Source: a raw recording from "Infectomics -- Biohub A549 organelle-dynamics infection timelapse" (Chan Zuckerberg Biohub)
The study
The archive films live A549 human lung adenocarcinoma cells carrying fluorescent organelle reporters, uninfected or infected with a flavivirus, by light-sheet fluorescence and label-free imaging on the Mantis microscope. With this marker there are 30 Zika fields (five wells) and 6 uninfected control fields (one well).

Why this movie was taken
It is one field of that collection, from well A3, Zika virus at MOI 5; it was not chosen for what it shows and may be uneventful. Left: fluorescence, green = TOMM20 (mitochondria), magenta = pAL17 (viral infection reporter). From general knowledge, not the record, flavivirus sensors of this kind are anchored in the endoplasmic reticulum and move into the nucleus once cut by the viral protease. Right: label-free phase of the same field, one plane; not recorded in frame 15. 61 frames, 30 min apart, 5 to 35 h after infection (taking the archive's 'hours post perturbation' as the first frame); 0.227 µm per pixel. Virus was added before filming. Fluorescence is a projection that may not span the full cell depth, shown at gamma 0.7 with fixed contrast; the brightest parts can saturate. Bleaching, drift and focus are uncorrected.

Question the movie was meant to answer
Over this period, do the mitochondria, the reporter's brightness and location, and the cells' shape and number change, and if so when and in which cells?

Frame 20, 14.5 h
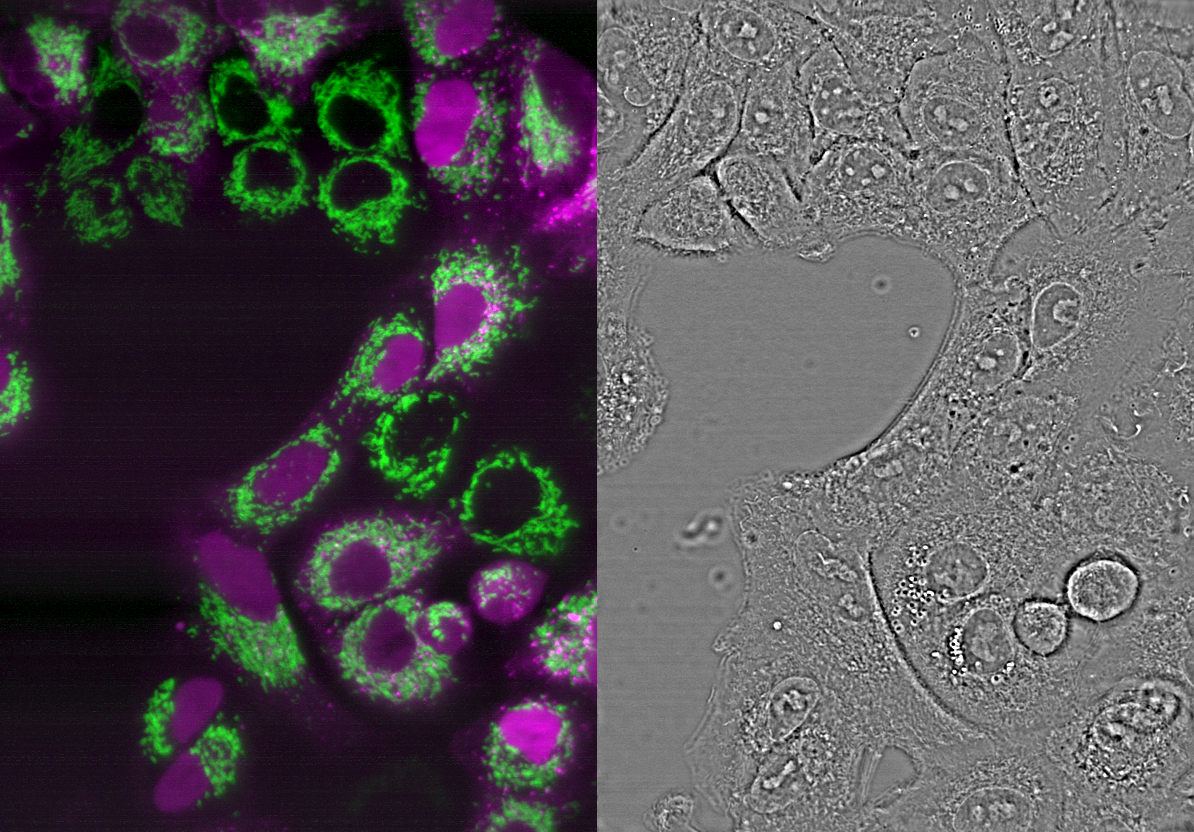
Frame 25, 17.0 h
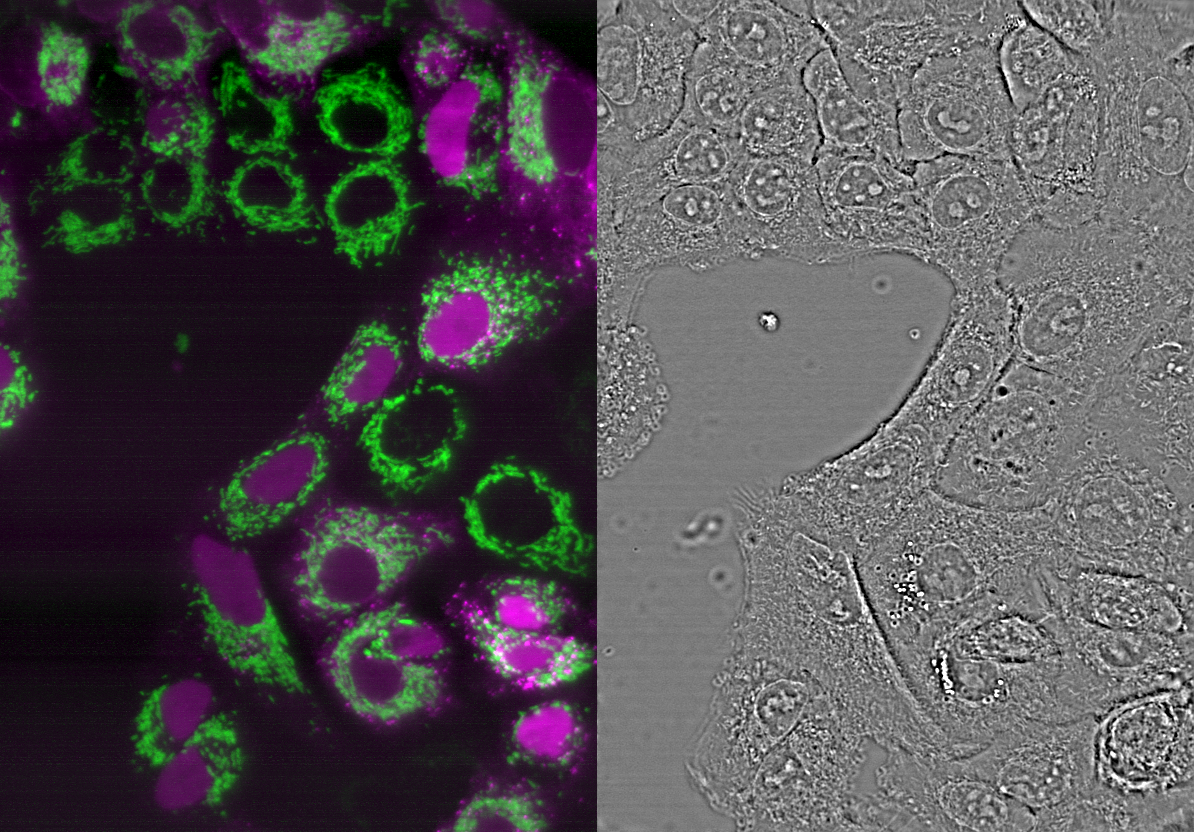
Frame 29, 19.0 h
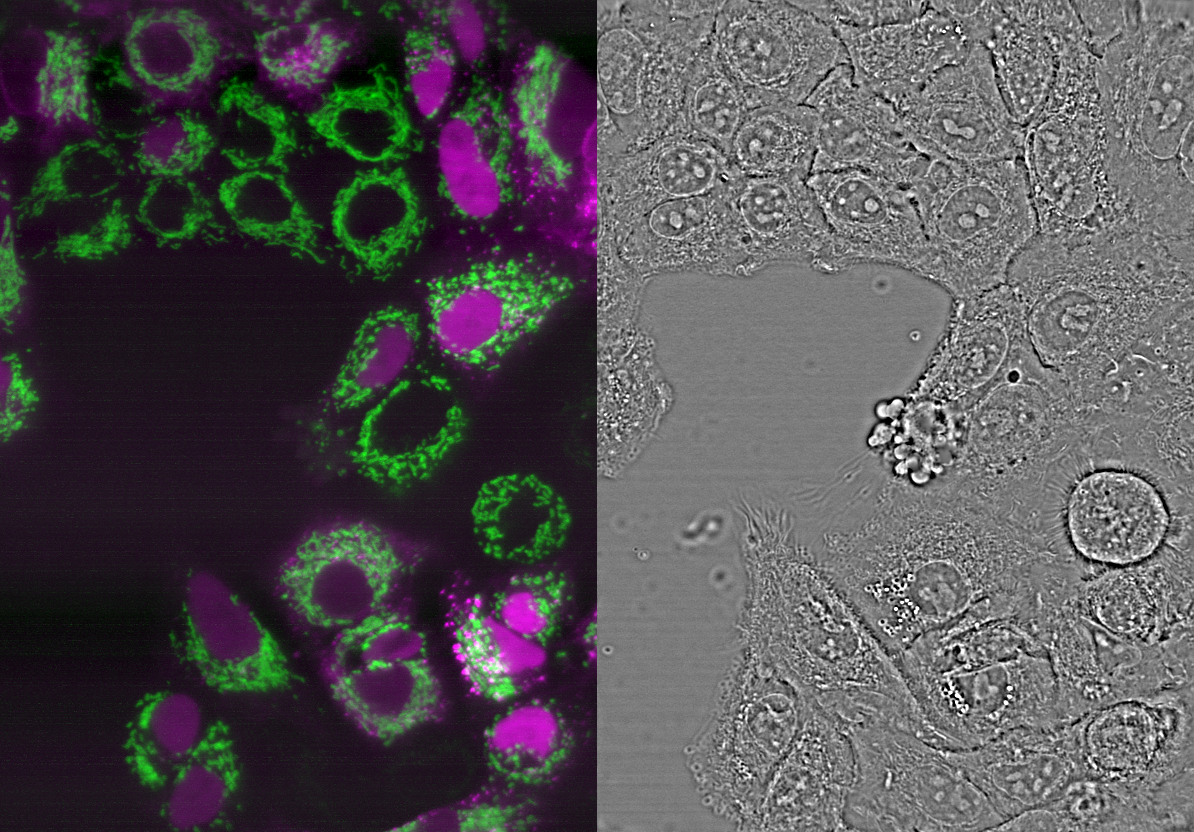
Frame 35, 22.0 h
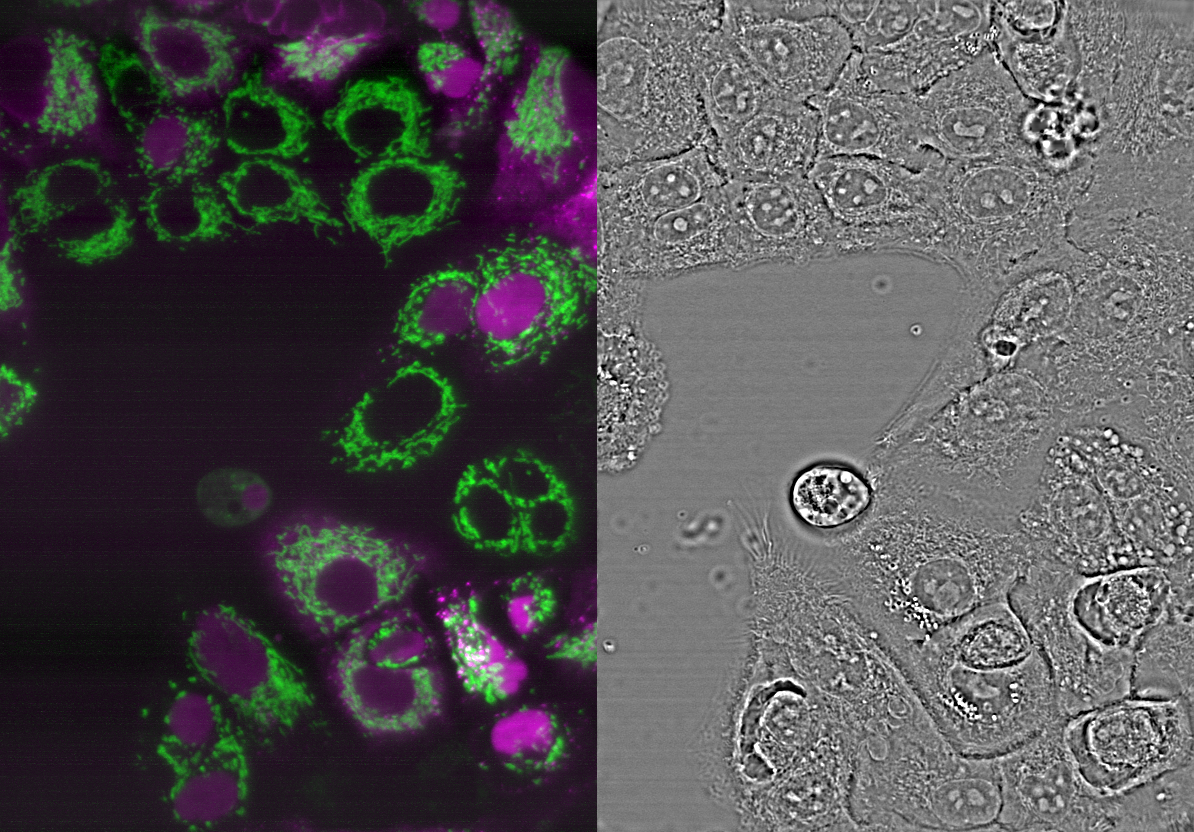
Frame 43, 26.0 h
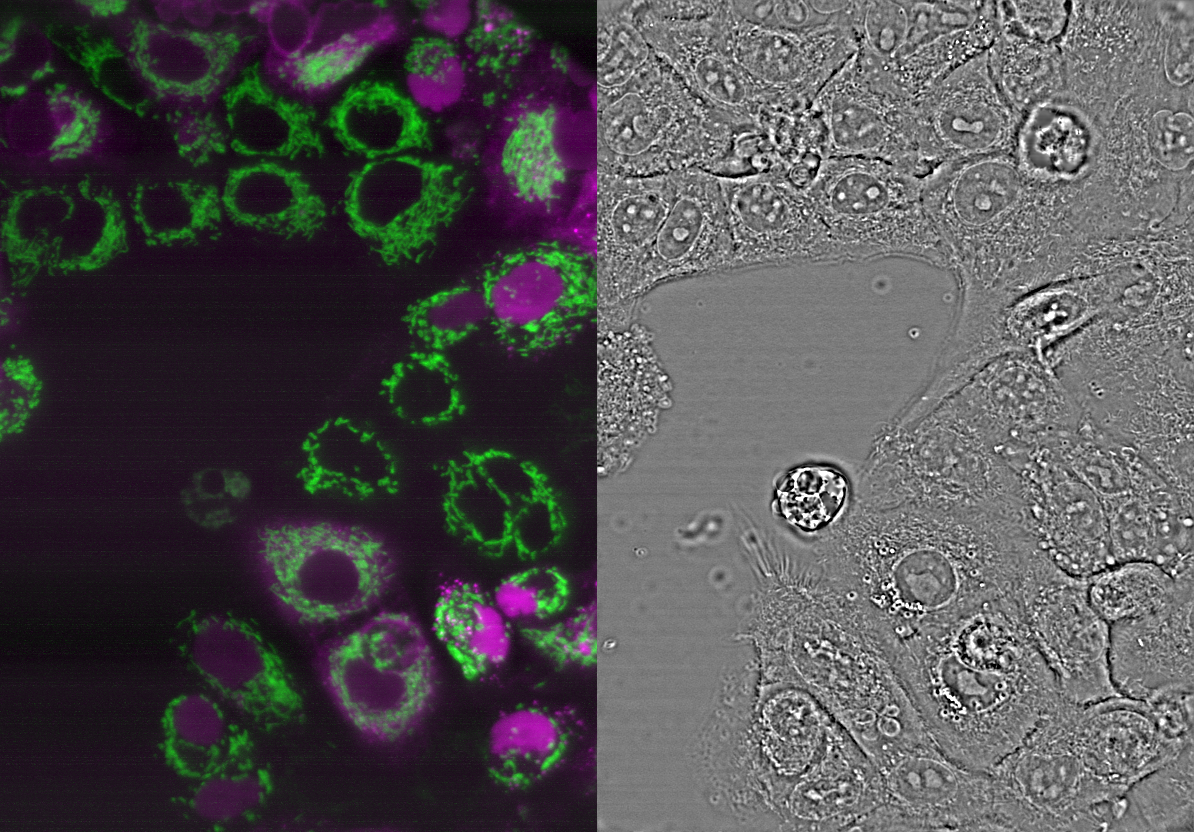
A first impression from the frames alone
A daughter of a suspected infected cell lodges in or over a neighbour, dies there, and the neighbour's reporter never shifts. Seen: the small rounded daughter touches the lower granular cell at 14.5 h. By 16-17 h it flattens into a notch in that cell, whose mitochondria curve around it. Its own mitochondria then line a sharp-edged compartment until about 25 h. At 25.5-26 h its nuclear pAL17 is lost and its TOMM20 becomes hazy, and a refractile body remains to 35 h while the host nucleus is pressed into a crescent. The host keeps its mitochondrial network and its nuclear pAL17 stays below cytoplasm. Known: entosis and engulfment can follow mitotic rounding, and inner cells are often killed. Inference: this may be cell-in-cell death of a virus-carrying cell, which would deliver a large viral load without detectable protease activity in the host for about 9 h. That could mean degradation of the virus, or a host that resists infection. Overlap without internalisation is not excluded.

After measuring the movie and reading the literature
Newborn cell sinks into neighbour and dies
In one Zika-exposed culture, the smaller of two newly divided cells pressed into a neighbour and died about ten hours later, and its remains stayed in a hollow that was probably inside that neighbour, whose infection reporter stayed outside the nucleus, as it also did in an adjacent cell that swallowed nothing.

The decisive tests are missing: no z-stack, membrane label, lysosome marker or viral antigen was available, so enclosure, digestion and infection of these cells are inferred. The event is one, in 1 of 6 movies; 0 of 3 other Zika and 0 of 2 control movies showed a comparable complete event at sparse sampling.

Cells that divide round up and loosen, and in some epithelial cancers a newborn daughter then pushes into a neighbour, is enclosed and usually dies: mitotic entosis. This movie probably shows such an event in Zika-exposed A549 cells.

What is seen. A cell with strong nuclear reporter rounds at 14.0 h and splits into unequal daughters at 14.5 h. The smaller indents the granular neighbour's nucleus within about an hour, and by 18-20 h lies behind a sharp phase boundary with crescent gaps, its mitochondria forming an inner ring. At 25.5 h its nucleus loses reporter and its mitochondria collapse; a granular body remains to 35 h beside a crescent-shaped host nucleus. From 29 h the compartment is a dark hole in the host's reporter, with signal all around.

What went against a simple reading. The pocket was open on one side at 17-18.5 h and rim coverage dipped again at 23.5 h. Host-level signal filled the compartment at 26-28 h. The inner nuclear reporter did not vanish suddenly: it fell from 0.52 to 0.20 between 15 and 25 h while the sister stayed at 0.6-0.9; but TOMM20 dipped with it at first, and an unrelated nucleus fell 42%, so depth and general decline may contribute. A projection that does not span the cell can make overlapping cells look nested and make a body vanish when it moves in depth. It would not readily produce the crescent nucleus in the single-plane phase image. Fluid gaps between cells in another Zika field also mimic vacuoles. I put internalisation at about 70%.

Infection. The host's nuclear-to-cytoplasmic reporter ratio stays below 1 in 45 of 45 frames; a brief rise at 15.5-17 h fits spill from the adjacent bright cell. The next granular cell, which swallowed nothing, does not shift either. All cells were exposed at MOI 5, and only about 9 h follow the death. The film supports neither degradation of virus nor resistance, and cannot tell whether host or virus killed the inner cell.

Crescent nuclei and host mitochondria around the vacuole are described for adherent entosis. What remains new is only the Zika-exposed A549 setting; searches found no such study, a weak negative. The archive's unshown 3D phase and virtual membrane channels would be the next test.

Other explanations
1. Deep indentation or overlap without sealing, or a gap between cells: about 30%. For: opening at 17-18.5 h, dip at 23.5 h; B3 shows intercellular gaps that look like vacuoles; at 26-28 h host-like signal overlies the body; partial projection. Against: late ring, crescent nucleus, granules round both.
2. Engulfment of an already dying cell rather than live invasion: about 15% as mechanism (overlaps with internalisation). For: reporter falls early, daughter is small. Against: inner nucleus and mitochondria stay distinct for about 10 h.
3. Virus-caused death of the inner cell irrespective of the host: not excluded; the sister looks rounded and hazy at 29.5 h and another strongly reporter-positive cell breaks up at 26.5 h.
4. Host resists or degrades virus: about 10%. Against as a specific effect: the upper granular cell does not shift either; at MOI 5 both were exposed from the start; 9 h may be too short.
5. Early fall of inner pAL17 is optical or general decline: quite possible. For: TOMM20 fell with it at 15-17 h and an unrelated nucleus fell 42% over 15-25 h. Against: TOMM20 then recovered while the reporter did not, and the sister did not fall.

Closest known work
Nearest: PMC5505699 (Durgan 2017, opened, passages read): mitotic entosis in adherent epithelial cells, including one daughter engulfed by a neighbour, basal occurrence in cancer lines (MCF7, HCT116), and death as the main inner-cell fate. Same: timing, one daughter entering, later death. Differs: no virus; A549 did not appear in the passages returned. What is left as new: only the setting, one Zika-exposed A549 example with a protease reporter in both cells.
PMC5624876 (Garanina 2017, opened, passages read): adherent A431/MCF7 entosis, 1.5-2% of cells, crescent outer nucleus, outer mitochondria around the vacuole, then degradation. Same morphology; no virus in the passages read.
PMC9640912 (not opened, abstract only): protease-cleaved ER reporter for dengue in live cells; no cell-in-cell in the abstract.
Searches for cell-in-cell with Zika, flavivirus, A549 or virus transfer returned no matching report; three searches of titles and abstracts are a weak negative.

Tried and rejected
Host nuclear rise at 15.5-17 h (N/C up to 0.96): rejected as a shift because the far-side ROI barely changes and the ratio falls again. Reporter loss only at 25.5-26 h: replaced by a gradual fall from 15.5 h plus a diffuse phase to 28.5 h. My earlier wording that inner TOMM20 did not dim with the reporter: corrected, it did from 15 to 17 h. Field-wide bleaching as the whole cause of that fall: unlikely because the sister does not fall, but a partial share is not excluded. B3 vacuolated cells as repeats: rejected, they sit in gaps between cells. A4 daughters at 17 h: rejected, they stay beside each other and neighbours. B4 bottom-right round body: indeterminate.

